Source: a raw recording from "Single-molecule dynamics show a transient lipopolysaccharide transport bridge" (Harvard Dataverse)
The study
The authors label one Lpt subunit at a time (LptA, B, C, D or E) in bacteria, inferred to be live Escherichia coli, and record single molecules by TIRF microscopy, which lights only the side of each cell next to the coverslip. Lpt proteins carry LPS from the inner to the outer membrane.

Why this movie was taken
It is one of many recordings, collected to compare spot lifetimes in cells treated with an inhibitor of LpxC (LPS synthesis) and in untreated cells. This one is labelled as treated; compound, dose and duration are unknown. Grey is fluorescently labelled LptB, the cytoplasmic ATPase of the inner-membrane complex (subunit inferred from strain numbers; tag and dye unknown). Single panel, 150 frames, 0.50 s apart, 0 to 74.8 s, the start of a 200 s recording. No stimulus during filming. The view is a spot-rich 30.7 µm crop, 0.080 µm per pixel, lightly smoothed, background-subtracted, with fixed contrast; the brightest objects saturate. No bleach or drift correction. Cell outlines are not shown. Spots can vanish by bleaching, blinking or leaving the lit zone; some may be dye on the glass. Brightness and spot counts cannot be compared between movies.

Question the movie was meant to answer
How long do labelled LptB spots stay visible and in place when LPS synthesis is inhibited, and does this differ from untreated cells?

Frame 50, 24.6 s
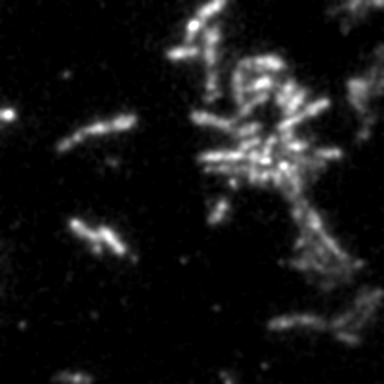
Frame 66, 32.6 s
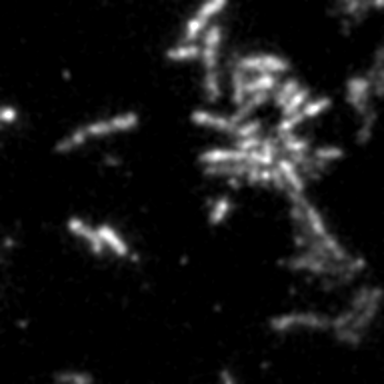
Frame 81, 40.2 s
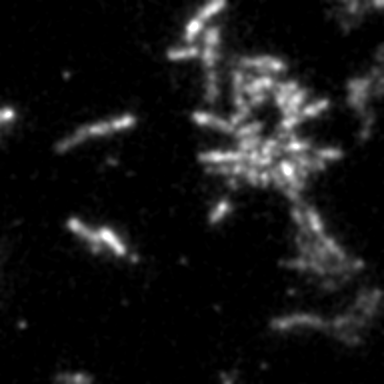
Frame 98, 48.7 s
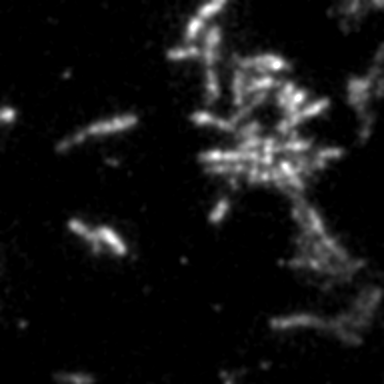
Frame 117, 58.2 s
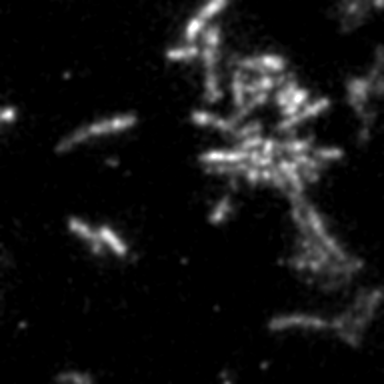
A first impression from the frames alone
LptB condenses into a very bright compact spot and spreads along the rod within about 1.5 s. Frames show an elongated signal at 38.2 s, a very bright compact spot at 40.2 s, and a signal extended along the rod again by about 41.7 s (notes). At the clip-average spread of about 0.01 µm²/s (notes), 1.5 s would give only about 0.2 µm of rms movement along the rod, so dispersal over much of a rod looks too fast for the average LptB. Inference: either a faster LptB population is briefly caught together and released, or blinking and overlap imitate this. Brief multi-complex capture under LPS starvation is not predicted by a simple bridged or unbridged picture.

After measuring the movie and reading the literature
A brief bright spot, likely ordinary molecular flicker
One end of a bacterium looked brightest and most compact for about half a second, but that end is bright in most frames, stays bright afterwards, and rises paired with nearby dips are no commoner in this or five other movies than chance alignment gives, so nothing shows that the transport proteins gathered and dispersed.

The tests that would settle this (unclipped raw data, fixed cells, sparse labels at 20-50 ms) could not be run, and the whole-rod total proved too noisy to decide. The claim is that LptB, the ATPase of the LPS export machine, gathered into a tight spot at one end of a cell and spread again within 1.5 s.

Part of it is seen, in 1 rod. At frame 81 (40.2 s) the inner end is bright, the outer half dim, and the light profile is the narrowest of 150 frames, about 2.9 SD below its mean. That goes against a dismissive reading, although the best of 150 frames is expected to be near that extreme and this one was chosen for its looks.

The rest is not seen. The inner end is the rod's brightest place in 117 of 150 frames, so LptB does not newly gather there. Nor does the spot disperse: its peak stays clipped through frame 89. The profile widens because the outer half recovers. With no dispersal there is no speed to explain.

The extra light is about 2,100-2,500 units. Thirty off-cell spots range from 270 to 3,003, so this is one bright emitter or several dim ones, and clipping makes it a lower bound. In apertures the three-frame rise is 1.85 SD, rank 4 of 142, and the outer dip 1.1 SD, or 2.0 SD on frame 81 alone. There the rod's total barely changes (z 0.26), as redistribution predicts; over three frames it rises (z 0.81), as arrival predicts. Injected events rule out only a sustained move of several bright molecules from the outer aperture.

The decisive test is pairing. If molecules left one patch for another, rises should coincide with neighbouring dips more often than chance. They do not in 0 of 6 movies exceed the count from signals shifted in time: 391 against 449 here, and lower than the shifted count in the five others, two untreated. In plain terms, all 6 fall below chance counts. Large rises do outnumber dips here, 74 to 28, so arrivals or unblinking are more likely than symmetric noise.

I infer chance coincidence of ordinary fluctuations of a few molecules; whether by diffusion, blinking or depth is untested. Clipping and smoothing of the supplied movie exaggerate the spot's compactness and steadiness, and the 75 s crop hides nearby context, but they did not create the three-frame rise. The record is silent and the source paper could not be opened. The nearest opened paper, on RNase E puncta, already shows short-lived inner-membrane spots. Nothing new is left to pursue.

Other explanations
1. Redistribution of molecules already on the rod with conserved total, by ordinary movement and without capture: about 10%. FOR: at f81 alone inner +1,968, outer -2,458, rod +671, z 0.26. AGAINST: the outer fall is not sustained, the three-frame rod change is +1,633, and the pairing is at chance level. Injected controls at quiet, less clipped times, three frames long: one moved molecule gives rod -212, one arriving +2,445, SD 1,055, so the total cannot decide for one molecule. Moving 2 or 4 from the outer aperture gives outer -4,567 or -8,569 (SD 690-830) against -1,055 observed. That excludes a sustained move of several model-bright molecules from the outer aperture only; it does not exclude dimmer molecules, a one-frame move, or molecules gathered from the whole rod.
2. Brief capture and release of several complexes because of LPS starvation: about 2%. FOR: narrowest profile at f81. AGAINST: no release, spot stays to f89; same signature at chance level in treated and untreated movies.
3. Overlap with a neighbouring cell or spot in the packed clump: about 6% as sole cause. FOR: crowding, fitted centres shift. AGAINST: site on the rod axis and usually bright.
4. Display clipping, smoothing, focus or lamp change as sole cause: about 2%. AGAINST: the inner band rises over three frames, no global jump. Clipping and smoothing do shape how compact and steady the spot looks.
The speed argument (0.01 µm²/s) rests on an average I did not verify and on dispersal that is not seen.

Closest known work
Nearest: PMC8546579 (opened), RNase E on the E. coli inner membrane forms short-lived puncta that come and go over seconds. Same: brief spots of an inner-membrane-associated protein. Differs: another protein, substrate-dependent, statistically established. Nothing is left as new here, because the present event is not above chance.
PMC4768149 (opened): AcrB-GFP foci in TIRF, stationary with TolC (D 6.8e-4 µm²/s), mobile without (3.5e-2 µm²/s). Same: transporter mobile or fixed by a trans-envelope link. Differs: no condensation event.
PMC5852019 (opened): trans-envelope link clusters and restricts TolA. Differs: colicin system, not 1-2 s events.
PMC5147803 (opened): confined diffusion of TonB and FepA. Differs: no capture event in the passages read.
PMC7536177 (opened): blinking over seconds gives false clusters in PALM. Same artefact class; differs in method.
PMC11898776 (opened): LPS delivery followed with a lectin; no LptB dynamics in passages read.
PMC10842706 (source): not openable.

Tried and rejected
Diffusion simulation: lacked immobile and overlapping background, fluctuated far more than the data (SD of inner/whole ratio 0.16-0.40 against 0.077); not used for D or copy number. The inner/whole ratio at f81 was 7th of 150.
Desaturating fit: hit its width bound at f81.
First event counter: NaNs in one movie; replaced by a check.
Whole-rod total with injections: cannot separate one moved from one arriving molecule.
Not possible here: fixed cells, sparse labels, 20-50 ms frames, unclipped raw data.

